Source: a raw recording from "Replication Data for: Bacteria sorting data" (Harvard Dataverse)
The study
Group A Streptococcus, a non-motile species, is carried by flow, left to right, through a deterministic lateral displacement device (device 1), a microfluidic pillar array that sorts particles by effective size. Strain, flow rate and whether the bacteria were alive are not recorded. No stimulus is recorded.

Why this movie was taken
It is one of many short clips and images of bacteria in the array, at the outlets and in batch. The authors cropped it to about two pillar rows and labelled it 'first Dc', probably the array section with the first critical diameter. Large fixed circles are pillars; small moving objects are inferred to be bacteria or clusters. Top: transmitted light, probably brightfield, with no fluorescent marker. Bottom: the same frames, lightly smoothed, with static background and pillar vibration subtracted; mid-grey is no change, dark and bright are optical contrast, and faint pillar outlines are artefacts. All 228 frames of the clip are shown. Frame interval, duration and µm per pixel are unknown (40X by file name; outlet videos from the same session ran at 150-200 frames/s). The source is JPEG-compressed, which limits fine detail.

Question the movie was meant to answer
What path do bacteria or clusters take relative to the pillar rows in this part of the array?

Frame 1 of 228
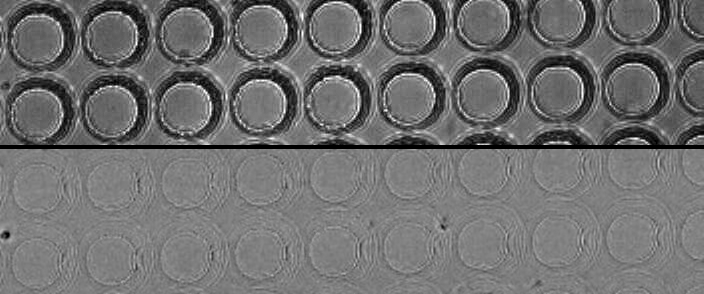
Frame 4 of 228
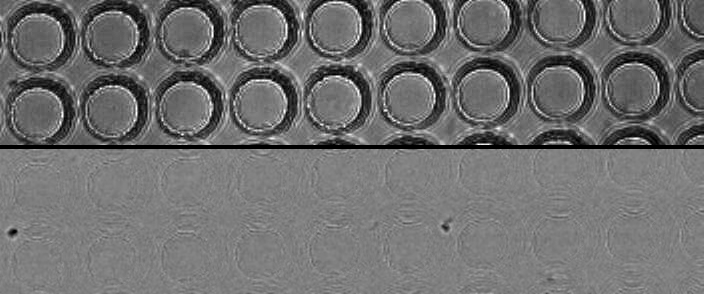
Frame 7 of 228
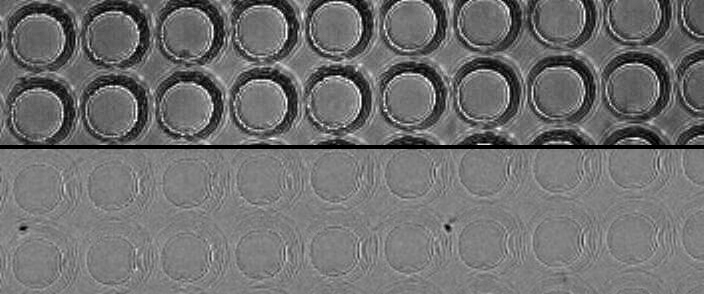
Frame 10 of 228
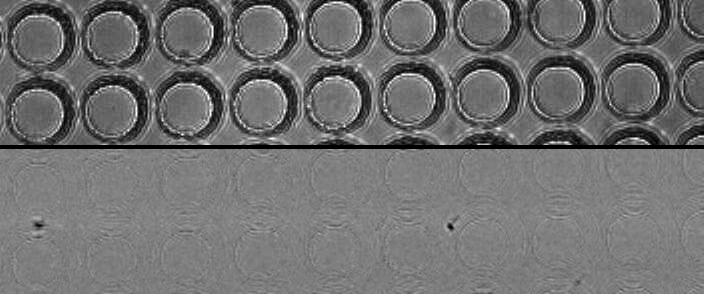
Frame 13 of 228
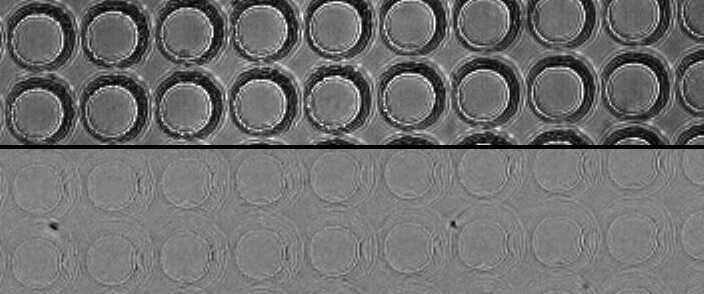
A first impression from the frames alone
A two-part body, probably a short chain, alternates slow and fast from one inter-pillar space to the next. Seen: the body crawls behind the sixth pillar (frames 1 to 13), crosses the space behind the seventh readily (about 33 to 46), nearly stops behind the eighth (about 65 to 85), then crosses the space behind the ninth readily (about 98 to 117). Interpolating between sheet frames, it takes roughly 30 frames from the seventh crest to the eighth and roughly 40 from the eighth to the ninth. Its dark end sits closer to the row in the two slow spaces and higher in the two fast ones. The notes explain each stall as slow near-pillar fluid but do not mention the alternation. Inference: an object with unequal ends that turns about half a turn per pillar would arrive in opposite orientation at successive pillars, so it would dip into slow fluid at every second one. If real, a chain's effective size and residence time would repeat every two pillars, which no single effective diameter describes. Only four spaces are covered, the first partly, so chance or local pillar defects remain possible. Part of the apparent speed change also comes from the dark end swinging around the body.

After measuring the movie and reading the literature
Lopsided bacterial cluster flips about once per pillar
A lopsided clump, probably of bacteria, carried past a row of tiny pillars turns about half a turn at each pillar and also lingers longer in every second gap, but a second flipping clump did not linger regularly, so the link between the two is unproven.

What failed comes first. Of seven bodies tracked in four clips, only one, the body the reader described, shows both a half turn per pillar and an alternating stay in the gaps. A second body with readable ends, in another clip, swaps ends at nearly every pillar but its residence does not alternate (p=0.40), and its one long stall came with the opposite end down. So the rotation is well supported; its effect on residence is not established.

The observed sequence is real. The body runs low and slow behind pillars 6 and 8, higher and faster behind 7 and 9. Its dark end dominates the picture and swings round, so I located both ends in about 40 frames. The swing supplies about half the contrast. The midpoint still lies 22, 26, 20 and 27 px above the row and needs 20.6 frames for the middle of space 7 against 28.5 for space 8; its mean speeds are 1.04, 1.46, 0.78 and 1.5 px/frame. If the centre of drag were at the faint end, little dwell difference and no height alternation would remain.

The half turn is direct: 161, 211 and 164 degrees per pillar, one way. Dark end down and upstream goes with slow. That this orientation causes the depth is inference.

Local pillars? A compact body in the same lane does not alternate; a faint follower does, at the same spaces. In another clip, apparently of the same lane, a second body is slow at the odd spaces, over nine spaces. Its p of 0.014 or 0.043 does not survive allowance for six bodies, and its appearance stops repeating in twos after space 6. Four gaps alternate by chance 42% of the time. Staying longer when lower was seen in all six bodies tested (r -0.65 to -0.91), so a stall itself is ordinary slow fluid near the row.

Could the data handling produce this? The images are a single-plane projection, background-subtracted and JPEG-compressed; tilt in depth can fade one end and shift an apparent centre. It is unlikely to make the axis advance the same way at three pillars in a row. Two comparison clips keep every second frame, and all clips are short crops that the authors chose and labelled 'displaced', so the counts are not population rates.

Nearest opened work, PMC5052630, already says that tumbling changes effective radius and couples to the array period, for red cells. Left as new is the per-pillar angle in a lopsided cluster at circular pillars. The deposit's own paper, on this very topic, could not be found or read.

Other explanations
Likelihoods are for the slow/fast alternation in B, as the main cause; orientation has the remaining 50%.

1. Chance sequence of deep dips: 25%. For: four spaces alternate by chance 42% of the time; other3 shows one isolated stall and no regular alternation. Against: orientation, height and direct speed all agree in B.

2. Local pillar or flow defect at spaces 6 and 8: 13%. For: follower C is slow at the same two. Against: compact A is not; the other4 second body is slow at odd spaces. That other4 shows the same pillars is inferred from positions and a mark near x 185, not recorded.

3. Tracking and optics, the bright-contrast end swinging about a smoothly moving body: 10%. For: about half the contrast is this, and weighting the faint end removes the dwell difference and the height alternation. Against: the two-end midpoint still alternates by 4-7 px in height.

4. Out-of-plane tilt or depth change in a single-plane projection: included in rival 3, not separable. For: the faint end fades and C is faint throughout. Against: the in-plane axis advances one way in every space.

5. Swimming or flow pulses: under 2%. Against: non-motile species (record, general knowledge); A crosses spaces 1-5 with dwells of 13.2-14.4 frames in the same clip.

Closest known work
Nearest opened: PMC5052630 (Sorting cells by their dynamical properties), passages read. It says tumbling gives a constantly changing effective radius, and that mismatch between red-cell motion and the periodic array sets how many pillars pass before a lane swap. Same: effective size depends on tumbling, coupled to the array period. Differs: deformable red cells and lane swaps, not lopsided clusters with an end swap per pillar.

Also opened at passages:
- PMC5446400: tumour-cell clusters rotated by asymmetric pillars so that they deflect. Differs: special pillars, no angle or dwell per pillar.
- PMC7770818 (review): critical size depends on orientation; cites sorting of S. pneumoniae by chain length and I-shaped pillars that rotate bioparticles. Those primary papers were not opened.
- PMC9611613: DNA rotation in DLD, thought to raise displacement as for clusters, bacteria and parasites.
- PMC13118485: cluster routing; mentions an earlier bacteria-cluster device; no per-pillar rotation in the passages returned.

Left as new: a measured rotation of close to half a turn per circular pillar in one body, an end swap in a second, and one body in which this coincides with alternating dwell.

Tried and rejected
- Mask midpoint as body centre: collapses onto the dark end when the faint end fades; replaced by a two-end track.
- Scripted two-end minimum speed at spaces 6 and 9: affected by the track ends; not used.
- Dark-only tracking of the bright/dark second body in other4: replaced by total-contrast tracking; dwell alternates both ways, height only partly (p=0.09 and 0.19).
- Two-end midpoint in other3: height alternates after space 3 (23.6, 26.4, 21.5, 24.4, 19.5, 23.2) and dwell partly, but the centroid does not; result depends on weighting, so not counted.
- Follower C's orientation: lag-1 and lag-2 similarity both 0.59; not readable.
- other2 body: heights partly alternate in spaces 1-6 (p=0.20), similarity shows no period two (0.77, 0.79).
- other4 first, near-round body: heights alternate weakly (p=0.06) with no visible orientation change, a warning that height alternation may not need lopsidedness.
- Repeated frames: smallest frame difference 4.65 grey levels, none found.
- A further angle-against-height test in other3 at several weightings: not run, call limit.

